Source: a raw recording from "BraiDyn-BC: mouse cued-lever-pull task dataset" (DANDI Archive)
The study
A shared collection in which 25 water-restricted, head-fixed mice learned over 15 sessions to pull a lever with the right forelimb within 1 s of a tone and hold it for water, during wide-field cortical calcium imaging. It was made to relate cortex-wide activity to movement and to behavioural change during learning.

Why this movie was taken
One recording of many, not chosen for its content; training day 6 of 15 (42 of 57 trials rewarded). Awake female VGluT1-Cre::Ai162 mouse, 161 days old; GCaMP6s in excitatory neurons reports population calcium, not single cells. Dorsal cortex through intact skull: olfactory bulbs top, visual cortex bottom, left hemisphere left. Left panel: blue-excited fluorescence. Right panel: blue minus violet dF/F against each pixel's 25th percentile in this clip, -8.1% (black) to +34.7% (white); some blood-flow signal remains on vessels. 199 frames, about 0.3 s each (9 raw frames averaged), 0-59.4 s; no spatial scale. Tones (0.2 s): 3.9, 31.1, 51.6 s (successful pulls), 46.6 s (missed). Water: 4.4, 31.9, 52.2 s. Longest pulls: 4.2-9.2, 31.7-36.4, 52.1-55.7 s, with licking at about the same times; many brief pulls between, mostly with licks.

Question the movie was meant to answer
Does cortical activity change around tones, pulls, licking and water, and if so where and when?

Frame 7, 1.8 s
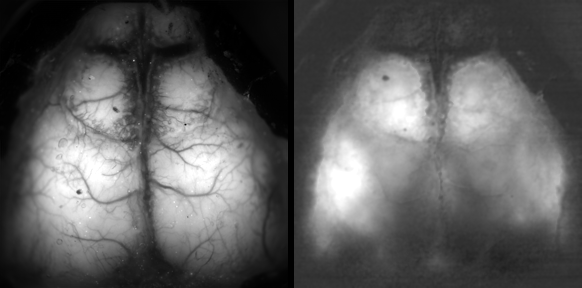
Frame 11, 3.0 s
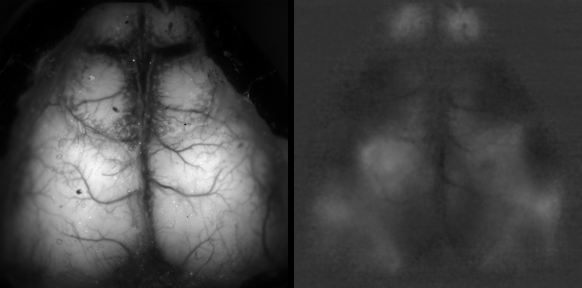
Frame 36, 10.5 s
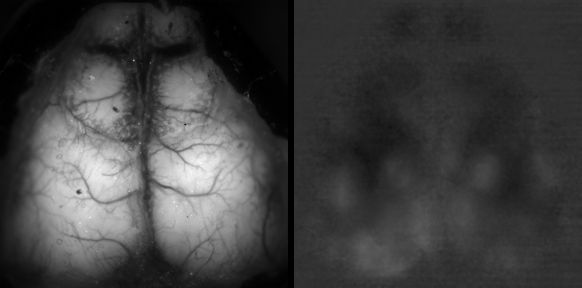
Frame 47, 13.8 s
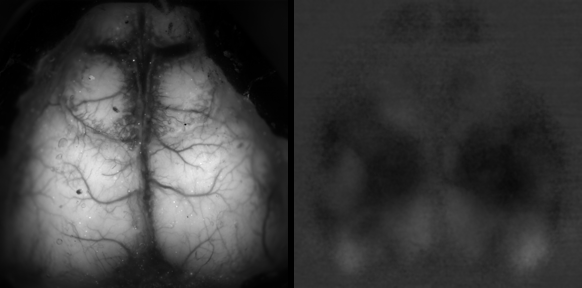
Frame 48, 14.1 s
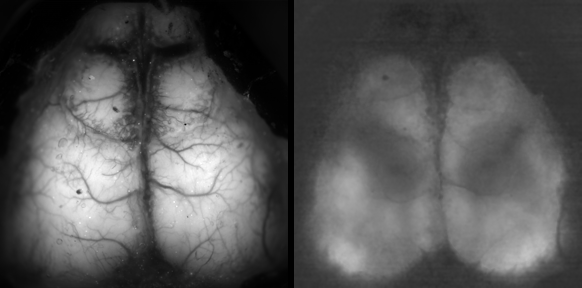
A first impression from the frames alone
The spontaneous near-global bursts could be aberrant interictal-like events of the GCaMP6 transgenic line rather than physiological whisking or quiet-state activity. Seen: some excitatory populations jump from near or below reference to the top of the scale in one or two 0.3 s steps. Five of the six bursts have no lever pull, most collapse within about 0.6 s (frontal 31% to 4% after 25.5 s), and several are followed by a deep trough. Known: some mouse lines expressing GCaMP6 broadly in excitatory neurons show large, brief, widespread epileptiform-like events without overt seizures, and the strongly driven TIGRE-type reporters are the ones to check. Inference: size, brevity, frontal/somatosensory focus and post-event depression all fit, an explanation the notes never weigh. Against it: the bursts vary in side and limb involvement, some build up over about a second, and one accompanies a pull, all of which fit normal activity. If true, it would change how spontaneous activity in this mouse is read.

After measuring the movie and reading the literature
Brief, very large brain-activity flashes in one mouse
In three of three one-minute clips of one mouse, large areas of cortex repeatedly flash for well under a second, a pattern almost missing from one clip each of three other mice; whether these flashes are epilepsy-like or a normal quiet-state burst was not tested and cannot be from calcium images alone.

What could not be tested comes first. Whether these bursts are epilepsy-like needs an electrical recording, the 30 Hz traces of whole sessions and the face video; none was available. A test that could be run, a stereotyped map, came out against it.

The bursts themselves are real: 6 of 6 named. Frontal and lateral somatosensory cortex of both hemispheres rise to about 25-31%, most in one or two 0.3 s frames, roughly halve in the next and are below the clip's reference within about a second. Raw blue fluorescence shows them (r = 0.98) and the image does not shift. Averaging nine frames cannot create such peaks, though it hides anything faster, and each clip is only one minute. Two corrections: 4 of 6, not 5, are clear of both pulls and licks; and visual cortex stays at -2 to 6% in all six, so they are not near-global.

The first reader offered amplitude against width as the test. Tall-narrow peaks number 8, 10 and 6 in 3 of 3 clips of mouse #122 (task day 6, rest, task day 7), and 0, 1 and 0 in single clips of three other mice. Matched selection without a width filter gives median widths of 0.64-0.68 s against 1.04-3.24 s. The contrast survives every threshold tried. It is a contrast in narrowness, not in amplitude bimodality: mouse #119 also favours two amplitude components, and on day 7 in #122 the preference is slight. One mouse of four is affected, so it says nothing about the genotype's prevalence.

Steinmetz et al. (PMC5604087, opened) recognised interictal-like events by this kind of plot; rate, size, anterolateral weight and symmetry match. Against this, visual cortex joins strongly in 10 of 26 events and hardly in 10, barrel dominance changes side, some events build up, and the source paper says its animals lack such activity, citing a figure I could not see. In the main clip bursts fall at lower body movement (P = 0.003), weakly so on day 7 and not at rest; this favours a quiet-state burst there but does not exclude spikes. Six of 24 narrow peaks lie near a pull.

Judgement (inference): quiet-state burst about 40%, interictal-like about 38%, unseen whisking or facial movement about 17%. Seen: a brief, large event class in one animal. Untested: its cause and mechanism. If interictal, it is a new case of a known kind, new only in this genotype among papers I opened and contrary to the dataset's quality statement for one animal. Decisive: the 30 Hz prominence-width plot for all 25 mice, alignment to face video, and LFP.

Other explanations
1. Physiological synchronous bursts of a quiet or drowsy state, strong in this animal (about 40%, slightly ahead). Seen, for: in the main clip bursts fall in lower-movement 2 s bins (0.73 v 1.01, P=0.003); variable maps; 18 of 24 narrow peaks lie away from pulls. Against or neutral: the movement relation is only a trend on day 7 (0.57 v 0.85, P=0.07) and absent at rest (1.12 v 1.44, P=0.22), where several bursts fall in above-average movement (1.6-2.3); phase-randomised surrogates give fewer such peaks (means 2.6, 5.1, 2.9; 95th percentiles 5, 8, 5; observed 8, 10, 6), though not none. Interictal spikes may also favour quiet states. Arousal state was not measured.
2. Unrecorded whisking, twitch or facial movement (about 17%). For: frontal plus barrel pattern, switching barrel side, 6 of 24 narrow peaks near or inside a pull. Against: no excess over chance at pull onsets (3/8, 3/11, 2/7; P 0.23-0.44) or licks (3/8, 2/7; P 0.22, 0.35), but 7-11 events per clip make that weak. Whiskers and face untested.
3. Imaging artefact, including motion, subtraction and averaging (under 3%): see the checks above.
Remainder: mixture, e.g. pull-related 14.4 and 15.9 s beside another class.

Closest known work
PMC5604087 (opened), Steinmetz 2017, nearest: interictal-like events in GCaMP6 lines, recognised by a distinct tall-narrow cluster. Same: rate, size, anterolateral weight, symmetry, no obvious behaviour; 1 of 5 Slc17a7-Cre;Camk2a-tTA;Ai93 mice and one GCaMP6s (Ai94) mouse affected. Differs: they had LFP; their events seldom or weakly involved visual cortex, whereas 10 of 26 here do so strongly; no Ai162 mice in their table. Left as new: only a candidate in one VGluT1-Cre::Ai162 mouse.
PMC12307678 (opened): same dataset; states absence.
PMC5550430 (abstract only): brief interictal events in induced focal epilepsy of V1; drug-induced.
PMC8253780 (abstract only): barrel cortices more correlated in quiet wakefulness than whisking; fits rival 1.
PMC10998915 (abstract only): viral GCaMP6s in dentate gyrus causes seizures; other route and region.
PMC13171100 (opened): Ai162 in macrophages; not relevant to neurons.
PMC13738511 (opened, abstract only available): cortex-wide dynamics in lever-pulling mice; passages seen do not mention aberrant events.
Daigle 2018 (Ai162; ref 28 by my recollection) was not found in the open set.

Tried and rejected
Saturation, motion, repeated frames and subtraction artefact: rejected. My first width and input-duration comparison used a lower prominence threshold for the other mice and a width filter only for #122, which was biased; replaced by matched selection. Crude deconvolution (assumed decay 0.5 per frame), matched at >15%: 1-2 input frames in all #122 events tested, 1-4 in other mice (9 peaks only); at >8%, 1-5 in both groups, medians 1-2 v 3. Amplitude bimodality as a marker specific to #122: rejected. Olfactory-bulb dip as a breathing marker: not significant in any clip (P 0.21-0.51). Pull and lick locking: no excess, weak test.

